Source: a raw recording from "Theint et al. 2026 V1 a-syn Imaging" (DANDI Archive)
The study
The authors inject primary visual cortex (V1) of Thy1-jRGECO1a mice with alpha-synuclein pre-formed fibrils, which seed aggregates like those of Lewy body dementias, or with a control solution, then image the awake mice through a cranial window over the following months.

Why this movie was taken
It is one of many recordings collected to compare spontaneous and visually evoked activity. This one is spontaneous activity in front of a black screen, 4 months after injection; the file does not say which injection the mouse received. Two-photon imaging, upper layers of V1, depth not given. Left: fluorescence of jRGECO1a, a red calcium indicator that brightens in neurons and their processes when they fire; it does not report aggregates. Right: same field, rise above each pixel's 30th percentile in this clip, black 0% to white +60%; faint flickering grain is photon noise. Pixels 1.1 µm; each panel about 0.4 mm wide. The clip is 59.6 s from a longer recording (about 10 raw frames/s), 4 raw frames averaged per frame (0.4 s). Frames are rigidly aligned; motion in depth remains, and bleaching is uncorrected.

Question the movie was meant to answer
Which neurons or processes, if any, change in brightness without a visual stimulus, when, and how strongly?

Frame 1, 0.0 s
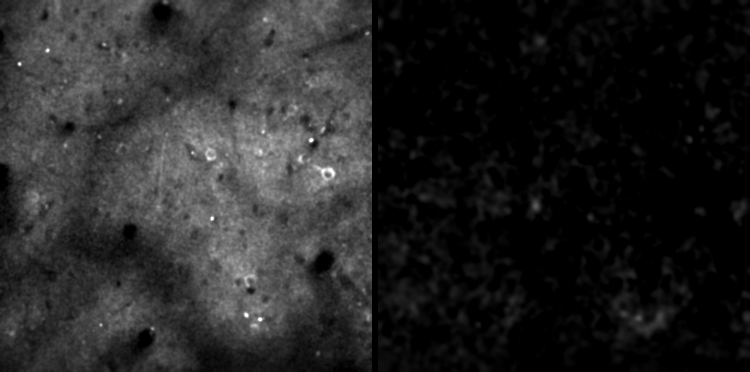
The tissue is upper-layer visual cortex of an awake mouse, where neuronal cell bodies sit in neuropil, a dense felt of dendrites, axons and synapses. Spikes and synaptic input open calcium channels, and calcium binding brightens jRGECO1a; pumps and buffers then clear the calcium. In V1 of other Thy1-jRGECO1a mice the signal halves in only about 0.1 to 0.2 s after a visual response ends (PMC6181368), less than one frame here, so a glow that lasts several frames probably means continued firing. With a black screen, activity should come mainly from ongoing cortical and thalamic input and from the animal's arousal state. The experiment asks whether alpha-synuclein seeding alters that activity, although this mouse's injection is unknown.

Indicator-filled neuropil supplies most of the resting glow. A few somata stand out as bright rings because the indicator fills the cytoplasm and largely spares the nucleus; strong expression or raised resting calcium could explain their brightness. The compact bright dots may be processes cut in cross-section or indicator accumulated in lysosomes, as known for jRGECO1a (PMC4846379). Blood vessels lack indicator, leaving round dark profiles where they probably dive through the plane and broad shadows where they probably run above it.

The network is near its quiet baseline: the bright ring cells show no clear rise, and only a small central spot and patches of neuropil in the lower half are weakly elevated, barely above photon noise.

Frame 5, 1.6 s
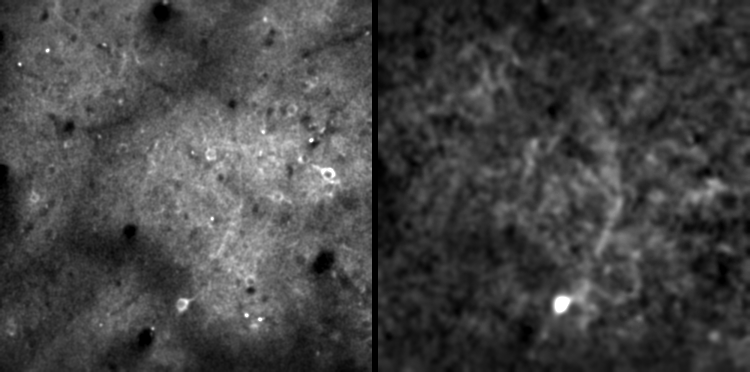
One neuron has begun firing, and within about a second activity rises across the surrounding network. Its soma, in the lower centre, was indistinct at rest but brightens at 0.8 s while most of its neighbours stay quiet, so this onset is probably a true calcium influx. It reaches the display limit of +60% by 1.2 s and keeps climbing, to roughly +140% in the fluorescence itself by 1.6 s; calcium is arriving faster than pumps clear it, which suggests a burst rather than a single spike. A short process leaving the soma also lights up.

The neuropil follows: it rises faintly, by about 4%, at 1.2 s, then by about 11% across most of the field at 1.6 s, far weaker than the soma. This probably reflects many axons and dendrites sharing input, perhaps with a change in arousal; one cell is unlikely to drive it. A thin, straight process, probably a dendrite, emerges above the active cell, but no continuous link shows it belongs to that cell. Some ring cells also look different at 1.6 s, so a small depth shift may contribute to these later changes.

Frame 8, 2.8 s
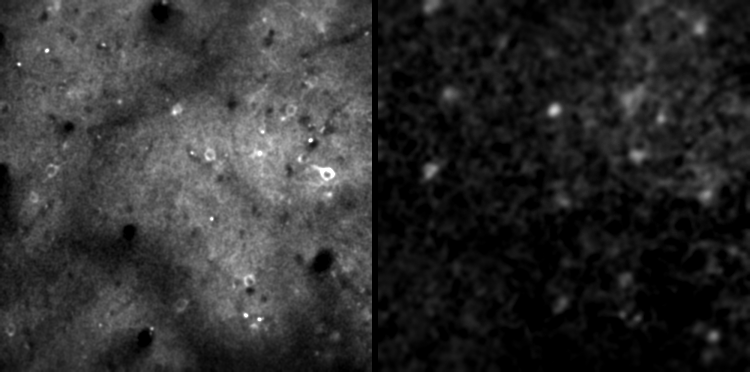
The burst neuron stops firing and clears its calcium while a few other cells brighten in scattered places. Its soma is still at the display limit at 2.0 s, falls to about +40% by 2.4 s and is only a faint ring at 2.8 s. Because the indicator itself can dim faster than one frame, this fall over two frames probably reflects firing that tapers off, followed by clearance by pumps and buffers.

The straight process is lost within 0.4 s, as a thin process can be when calcium entry stops. The neuropil falls more slowly: it drops by about a third at 2.0 s, holds near 8% at 2.4 s and halves by 2.8 s. That lingering rise fits input shared across many cells. A ring cell a little inward of the left edge comes into view at 2.0 s, so a small depth shift may also contribute.

At 2.4 s a compact structure just below the bright ring cell rises strongly for one frame, and so does neuropil toward the upper right. A small cell above centre appears then and strengthens by 2.8 s, while the cell inward of the left edge stays modestly raised from 2.0 s. These may be brief, staggered firing, but focus could also reveal them.

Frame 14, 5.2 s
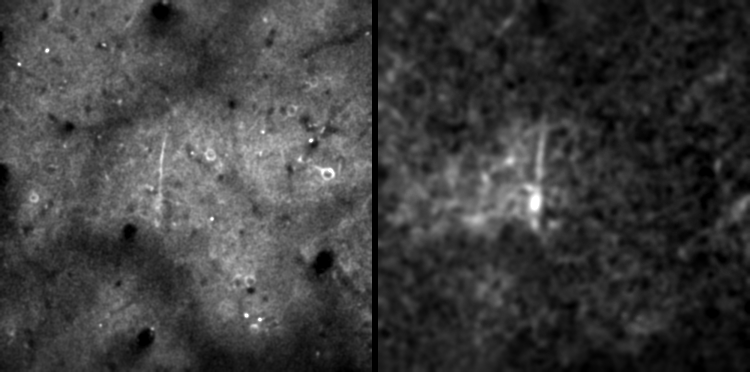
The small cell above centre, left open earlier as weak firing or a focus effect, now looks like genuine strong firing. It reaches the display limit by 3.2 s and holds through 3.6 s, then fades over about a second and is nearly at baseline by 4.8 s, while much of the field changes little around it. That suggests a burst that tapers off, then clearance by pumps and buffers. The small cell inward of the left edge is quiet by 3.6 s; the upper-right neuropil rises again at 3.2 s, then subsides, leaving the network near its floor at 4.4 to 4.8 s.

At 5.2 s, within one frame, a straight process about 100 µm long appears left of centre, probably a dendrite, with a compact swelling at the display limit and a raised neuropil patch beside it. Active branches or shared input could explain the patch. But several small cells and dots vanish at once, so a depth shift probably helped bring the process into view; its onset is uncertain.

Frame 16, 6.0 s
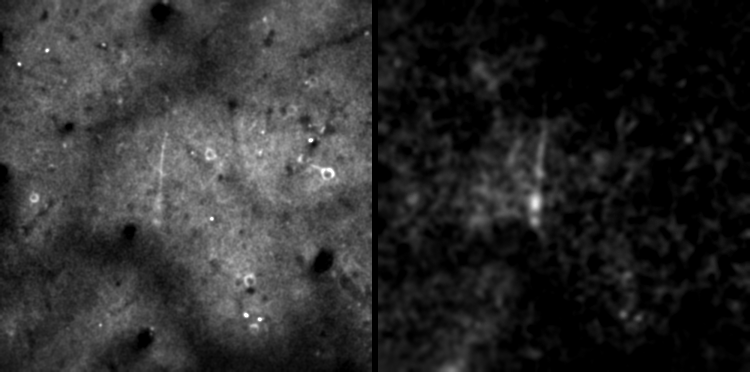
The straight process left of centre carries a calcium rise that strengthens, then starts to clear. At 5.6 s its swelling stays at the display limit and looks larger, a second bright spot appears farther up the shaft, and a short offshoot and a tail stand out beside and below the swelling. That shape suggests a dendritic branch point, perhaps of an apical dendrite climbing to its tuft. By 6.0 s the shaft and swelling are dimmer but still clearly raised. The fine resting pattern of the tissue barely changes between 5.2 and 6.0 s, so the plane holds still and the fade is probably real calcium clearance.

The neighbouring neuropil also peaks at 5.6 s, reaching toward the left edge, where a small ring cell close to the edge brightens to the display limit for one frame. Shared input or the dendrite's own tuft could explain the patch. Both drop sharply by 6.0 s as much of the field darkens. With the plane steady, input to many cells has probably fallen together, and thin processes can clear calcium within a frame.

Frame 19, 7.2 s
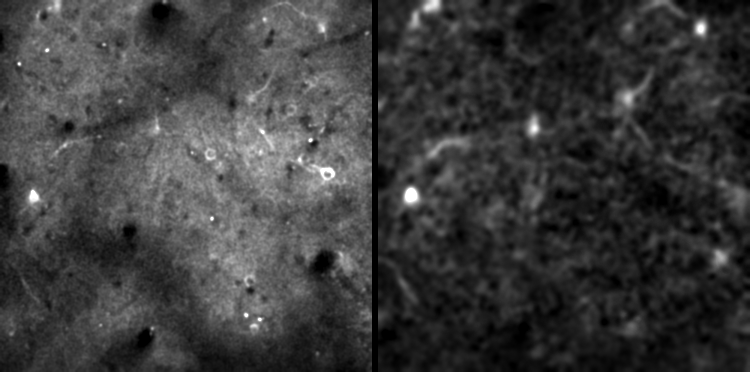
Two cells on the right side fire first, then many processes across the field stand out together. At 6.4 s the bright ring cell and the process leaving it rise together, the soma nearly to the display limit, while the long dendrite is nearly gone and most neuropil sits at its floor. The cell then falls to about +40% at 6.8 s and +16% at 7.2 s. A soma beside the lower-right vessel starts to rise at its lower edge at 6.4 s, peaks at 6.8 s and is weaker at 7.2 s. Both smooth declines fit calcium transients, the soma near the vessel lagging by about one frame.

By 7.2 s the left-edge cell has gone from modestly raised to the display limit, its dark nucleus hidden. A burst could do this, but so could imaging through the cell's cap. Curved and branching processes, probably dendrites, appear almost at once in separate places, and a spot marks the upper end of the former dendrite's path, perhaps the same oblique branch cut at another depth. The resting pattern drifts away from that of the dendrite's plane over these frames, so depth probably exposes part of this pattern, while arousal-linked input could add real activity.

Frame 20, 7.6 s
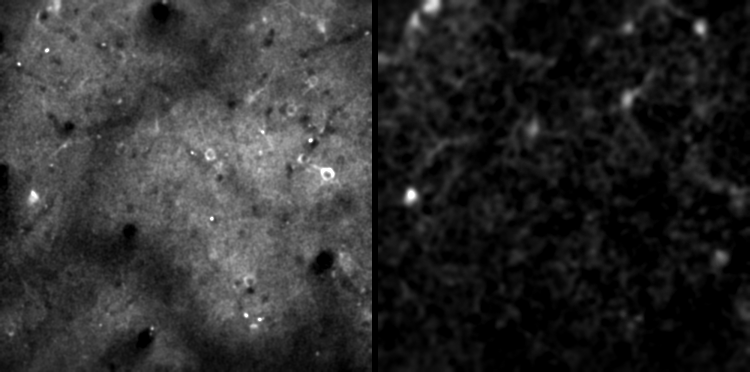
The widespread brightening of processes largely collapses within 0.4 s, while the left-edge cell keeps most of its signal. The curved process above that cell, the branching one toward the upper right and the one near the lower left corner all dim together, the first two still faintly visible, and the neuropil drops from about 8% to 3%. The fine resting pattern of the tissue stays closely matched between the two frames, so the plane has probably not moved much. Separate dendrites more likely lose calcium in step because a shared input has ended, and jRGECO1a can dim that far within one frame.

The left-edge cell is smaller and dimmer, though its core remains at the display limit and no dark nucleus has reappeared. Slower clearance from a soma after a burst would fit, or a few spikes still arriving. The spots at the upper left edge also persist, whereas the soma beside the lower-right vessel keeps fading, consistent with calcium clearance.

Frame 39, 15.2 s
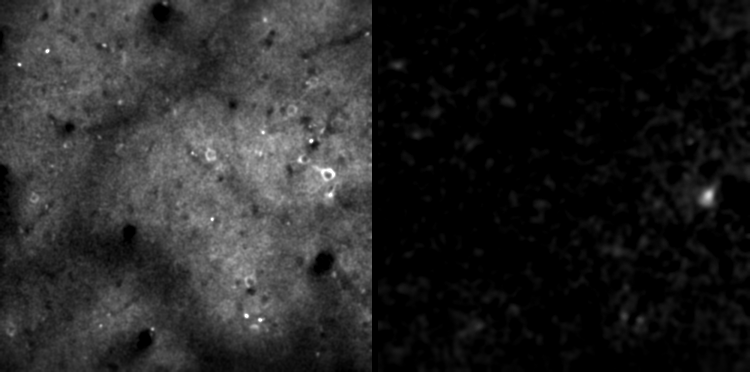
Activity falls back toward baseline, then returns in brief, local episodes. By 8.8 s most neuropil is at its floor and the left-edge cell is again a dim ring with a dark nucleus, fitting calcium clearance, a return of focus, or both. At 10.0 s the upper-edge spots and the soma beside the lower-right vessel rise weakly together, so the soma's earlier fade is less clearly simple clearance; shared input or recurring depth motion could explain the return.

The upper neuropil stays slightly raised at 11.2 s, with a short process among it, and is quiet by 12.8 s. At 14.0 s a straight process and swelling reappear, probably the earlier dendrite, again with raised neuropil nearby. Repeated input to that dendrite is plausible, but so is a repeated depth excursion.

By 15.2 s both are gone, and a compact structure just below the bright ring cell rises strongly. The ring itself does not rise, so this is probably a separate small soma or process becoming active, though local focus remains possible.

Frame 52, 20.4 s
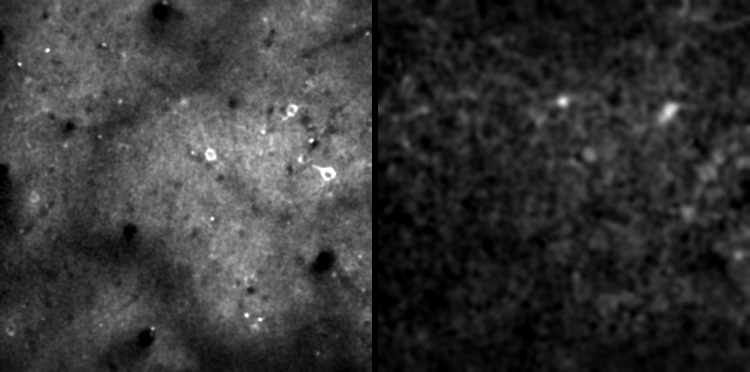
The neurons keep firing sparsely and in turn, ending with two cells active while the neuropil rises broadly. The compact structure below the bright ring cell drops from about +40% to +12% within one frame, flickers weakly to about +20% at 16.0 and 16.8 s and is gone by 17.6 s. A brief transient with a few later spikes would fit, but the tissue's resting pattern also changes sharply at 15.6 and 16.8 s, so focus remains possible.

The central ring cell brightens at 16.0 s together with a thin process above it, probably its own dendrite, and again at 18.8 s and more weakly at 20.4 s. Between these rises, at 17.6 s strongly and 19.6 s weakly, the straight process and swelling left of centre return. This alternation suggests the tissue is moving between two depths, so these repeats are not secure evidence of repeated firing. A small ring cell left of that process rises over 17.2 to 17.6 s, with the surrounding neuropil.

By 20.4 s the upper-right ring cell and a short process leaving it approach the display limit. Its dark nucleus is still visible, so true influx is plausible. The upper end of the cell above centre also brightens, perhaps from shared or arousal-linked input.

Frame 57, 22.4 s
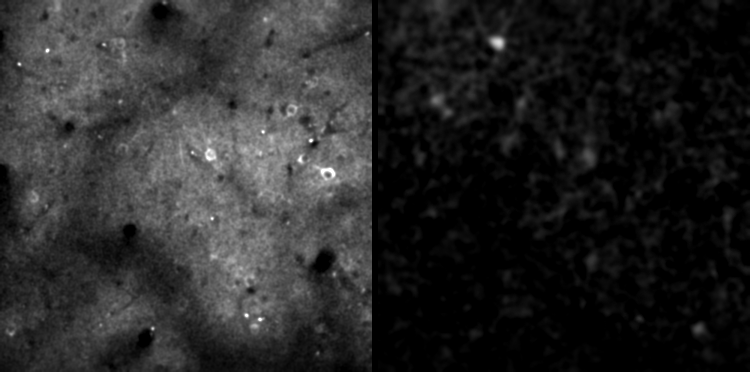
Three neurons fire nearly together, then fall quiet over about a second. At 20.8 s the upper-right ring cell, the compact structure below the bright ring cell and the cell above centre, the same cell that burst at 3.2 s, all reach the display limit at least in part. For the compact structure this is the third strong rise, after 2.4 and 15.2 s. The upper-right cell halves by 21.2 s but lingers near +25% to 22.0 s; the compact structure declines in steps, and the cell above centre holds until 21.2 s, then fades. These unequal decays, with the tissue's resting pattern steady, argue for real calcium transients in separate cells, perhaps recruited by the same input.

As they fade, a long branching process, probably a dendrite, rises weakly beside the bright ring cell, clearest at 21.6 to 22.0 s along with the nearby neuropil. It may carry local synaptic input, but nothing links it to a particular soma. The central ring cell also rises modestly at 22.0 s.

By 22.4 s the branching process is gone and most neuropil sits at its floor, while a cell toward the upper left, faint at 22.0 s, becomes strongly raised with fine processes fanning from it. The resting pattern changes no more than usual, so it is probably firing, although focus is not excluded.

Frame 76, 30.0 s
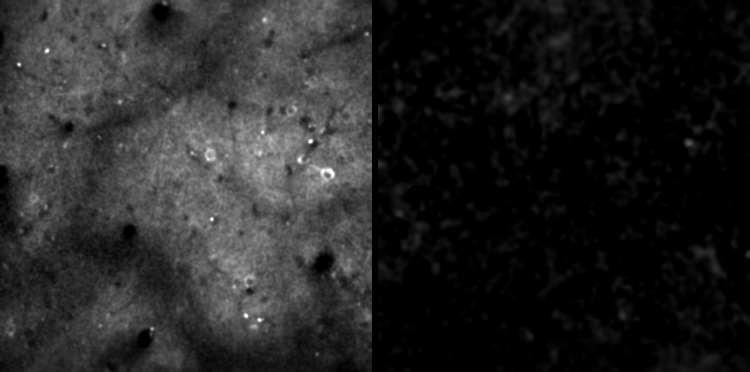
The network stays mostly quiet here, interrupted by one longer episode that spans much of the field. The strongly raised cell toward the upper left holds at 22.8 s, drops by 23.2 s and is back at its floor by 23.6 s. Calcium clearance could explain that, but the straight dendrite and its swelling left of centre reappear at 23.2 s as the tissue's resting pattern changes abruptly, so a depth shift probably contributes. Through 26.4 s only scattered rises remain, the clearest a single-frame rise of the upper-right ring cell, to about +35% at 25.6 s.

From 27.2 s the neuropil rises weakly across much of the field. The straight dendrite returns with it; its swelling climbs to about +50% at 28.0 s and is fading at 28.4 s, and a spot on the lower edge of the soma beside the lower-right vessel brightens alongside. Shared or arousal-linked input could recruit them. However, the resting pattern at 27.2 to 27.6 s again resembles the plane in which the dendrite was first seen, and it jumps at 28.0 and 28.4 s, so the dendrite probably reappears at least partly through motion in depth.

By 28.8 s nearly everything is at its floor, leaving only a trace at the swelling. At 30.0 s the neuropil is barely raised and no soma shows strong firing.

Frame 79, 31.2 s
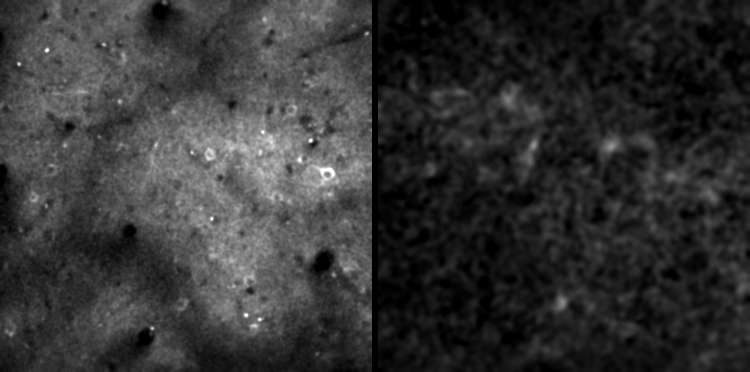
The neuropil leaves its floor and holds a weak, widespread rise for about a second, longer than the earlier episodes that collapsed within one frame. It begins at 30.4 s and by 30.8 s is strongest through the middle and right of the field. Many axons and dendrites receiving modest shared or arousal-linked input could produce this, with no soma bursting strongly.

Within it, a thin process toward the upper left appears at 30.4 s and weakens but persists through 31.2 s, beside a small raised spot above and left of centre that also lasts. By 31.2 s, a patch just right of the central ring cell, a short stretch of process left of centre and a small lower-centre cell, the one that burst at 1.6 s, rise moderately, well below the display limit. The short process lies about 10 µm to the side of the recurring dendrite, whose swelling is not raised, so it is probably a different branch. However, that lower cell and another below the bright ring cell come into view as rings while a neighbouring ring fades, so motion in depth probably contributes and coordinated firing is unproven.

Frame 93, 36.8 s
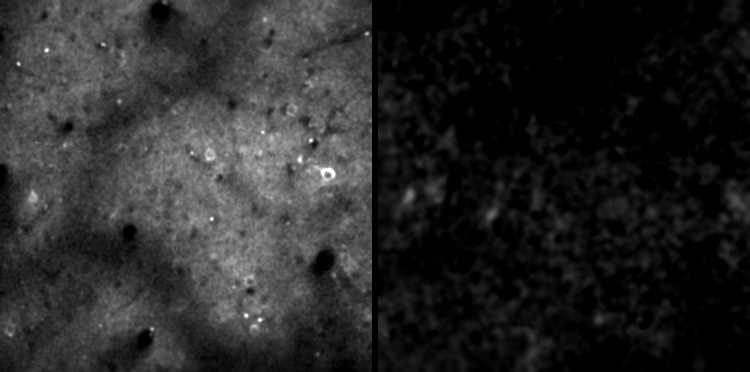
The weak network-wide rise of the last note grows into firing in a few neurons, then collapses. At 32.0 s the neuropil is at its strongest of this episode and the lower-centre cell reaches the display limit; a small structure below the central ring cell comes close to it, and a small ring cell below and left of the bright ring cell rises moderately. The lower-centre cell holds through 32.4 s, falls to about +45% at 32.8 s and stays weakly raised through 34.0 s while the structures around it change, so calcium influx and gradual clearance now explain it better than focus alone.

At 33.2 s the neuropil has subsided, but the compact structure below the bright ring cell is strongly raised and the left-edge cell moderately so. The curved process above the left-edge cell returns, vanishes by 34.0 s and reappears with other processes at 36.0 s, resembling the 7.2 s episode; shared input could drive this, with motion in depth a possible contributor.

Between these episodes, at 34.4 to 34.8 s, most neuropil is low or at its floor and the bright ring cell rises modestly. By 36.8 s the network is quiet again, except for weak rises in the left-edge cell and in a patch of neuropil inward of it.

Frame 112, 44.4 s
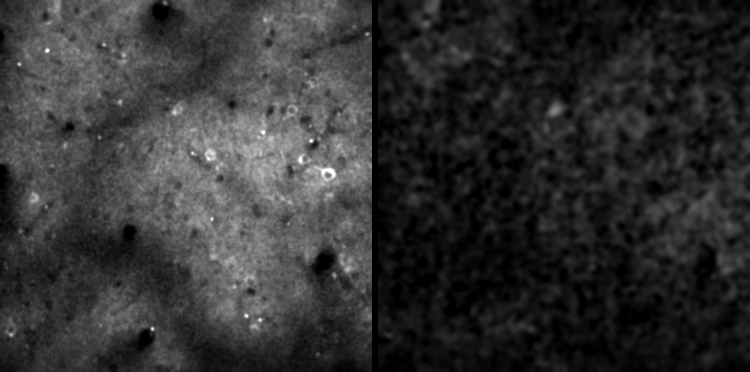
Individual neurons fire one after another against a mostly quiet network, then a weak, broad neuropil rise returns. At 37.2 s a spot at the right edge brightens with processes fanning from it. The left-edge cell climbs from modestly raised to the display limit by 38.0 s and is nearly quiet at 39.2 s. This time its curved process does not come up with it and most ring cells keep their appearance, so a burst followed by calcium clearance is likely. The soma beside the lower-right vessel rises at 37.6 to 38.0 s.

At 40.4 s the upper-right ring cell and the cell above centre, the one that burst at 3.2 s, reach the display limit together, as a smaller cell near the upper-right corner rises. The cell above centre is back near baseline by 41.2 s, while the upper-right cell fades over about a second. Shared input may have recruited them. The cell above centre then bursts again, alone, at 42.0 to 42.4 s. Its second rise, from a quiet baseline, shows separate firing, and neuropil beside the lower-right vessel rises with it, perhaps from local input.

A structure at the upper edge rises three times, near 38.8, 40.8 and 42.8 s, falling back between, as expected of repeated firing. At 44.4 s the broad rise comes with a third, smaller rise of the cell above centre, and motion may contribute.

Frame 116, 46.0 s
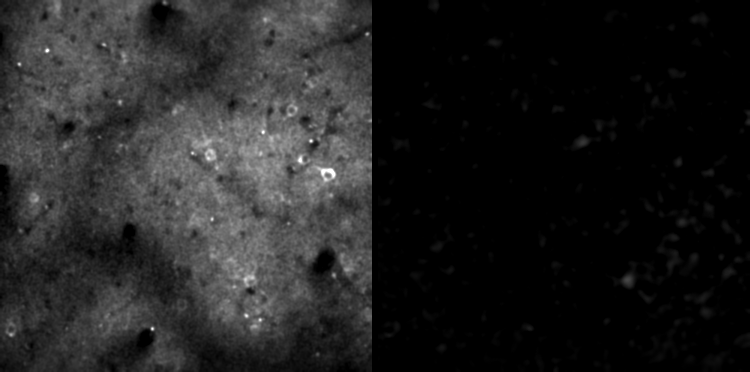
The weak network-wide rise ends within 0.4 s, and then three neighbouring structures on the right brighten together for a single frame. By 44.8 s most neuropil has dropped back, and the small rise that the cell above centre showed at 44.4 s fades with it.

At 45.2 s the compact structure below the bright ring cell rises strongly, as does a spot on the lower edge of the soma beside the lower-right vessel, while the bright ring cell rises moderately and the left half stays quiet. The rest of that lower-right soma is not raised, so the spot may be a process against it or only its base. Input shared by this local group could recruit them. By 45.6 s only the ring cell keeps a modest rise. The tissue's resting pattern changes no more than usual over these frames, and jRGECO1a can fade this quickly after a few spikes, so weak, brief firing fits; a small change of focus is not excluded.

The neuropil rises faintly again at 45.6 s and is near its floor by 46.0 s. A lower-centre ring cell beside a small vessel, not the one that fired at 32.0 s, then looks clearer but is only slightly raised, so firing is doubtful.

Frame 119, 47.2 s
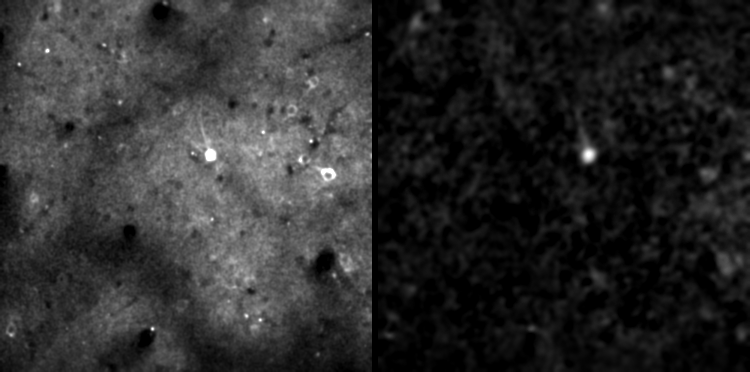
The central ring cell now fires its clearest burst of the clip, while the network around it rises only weakly. At 46.4 s the thin process above its soma is already at its brightest and short arms cross just above the cell, while the soma is only weakly raised. By 46.8 s the soma is close to the display limit, and it stays there at 47.2 s. Sustained calcium entry through repeated spikes would explain this; the dark nucleus disappears partly because the cell saturates the display. The bright ring cell and several others keep their shape, and the tissue's resting pattern is steady, so focus alone is unlikely.

The upper process joins the soma and stays raised, strengthening the earlier view that it is the cell's own dendrite. Its rise a frame before the soma's could reflect dendritic input that helped start the burst, but at 0.4 s per frame this order is only suggestive. The crossing arms fade by 46.8 s, so they may belong to another process.

The neuropil rises faintly from 46.8 s and more widely by 47.2 s, with the soma beside the lower-right vessel weakly up. Shared or arousal-linked input may contribute.

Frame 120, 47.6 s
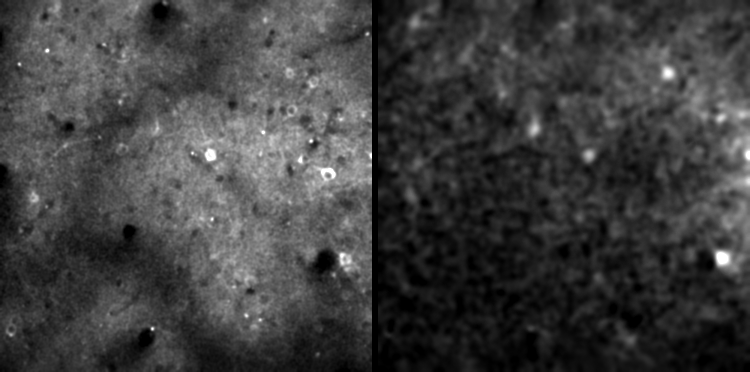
The central ring cell's burst ends as activity shifts to other cells and to the neuropil of the upper and right parts of the field. Its soma falls to about +40% and its dendrite sinks to its resting level, as expected if calcium entry has stopped and the thin process clears faster than the soma.

The soma beside the lower-right vessel climbs from weakly raised to the display limit, and a small upper-right cell, weakly raised a frame earlier, does the same. A spot at the right edge also reaches the limit, with neuropil fanning around it, while the lower left rises far less. That uneven spread fits input shared by part of the local network.

The upper-right cell now shows a clear ring, another ring emerges left of centre, and a spot appears at the upper end of the recurring dendrite's path, without its swelling. Filling with calcium-bound indicator can make a dim cell's ring visible. The fine resting pattern elsewhere stays closely matched to the frame before, so these changes are better explained by real firing and clearance than by motion in depth.

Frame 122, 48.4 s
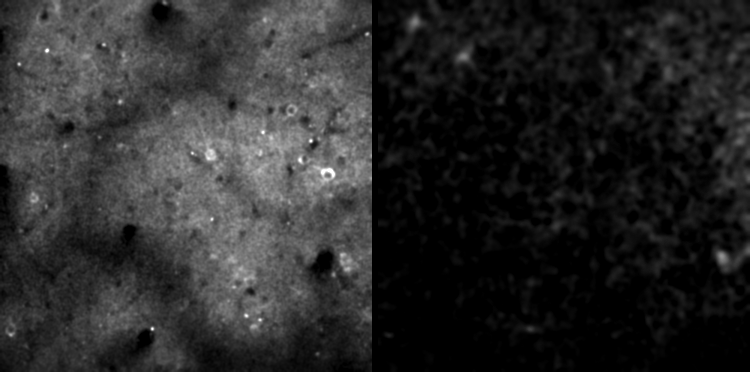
The network falls back to quiet as the recently active neurons clear their calcium at different rates. The central ring cell is down to a weak rise by 48.0 s, and its dark nucleus is visible again. The small upper-right cell drops to a moderate rise, while the soma beside the lower-right vessel stays strong and becomes weak only at 48.4 s. The tissue's resting pattern stays matched through these frames, so this staggered fall fits pumps and buffers removing calcium after firing stops, with the lower-right soma probably firing longest.

The right-edge spot is weaker by 48.0 s, and the neuropil around it fades more slowly and is still faintly raised at 48.4 s, perhaps from lingering local input. By then the small upper-right cell's ring has faded from view and a neighbour's is dim, as expected of cells that show mainly when calcium is high, while the nearby ring cell that was quiet throughout keeps its shape. Two small upper-left structures remain weakly raised, too faint to establish firing.

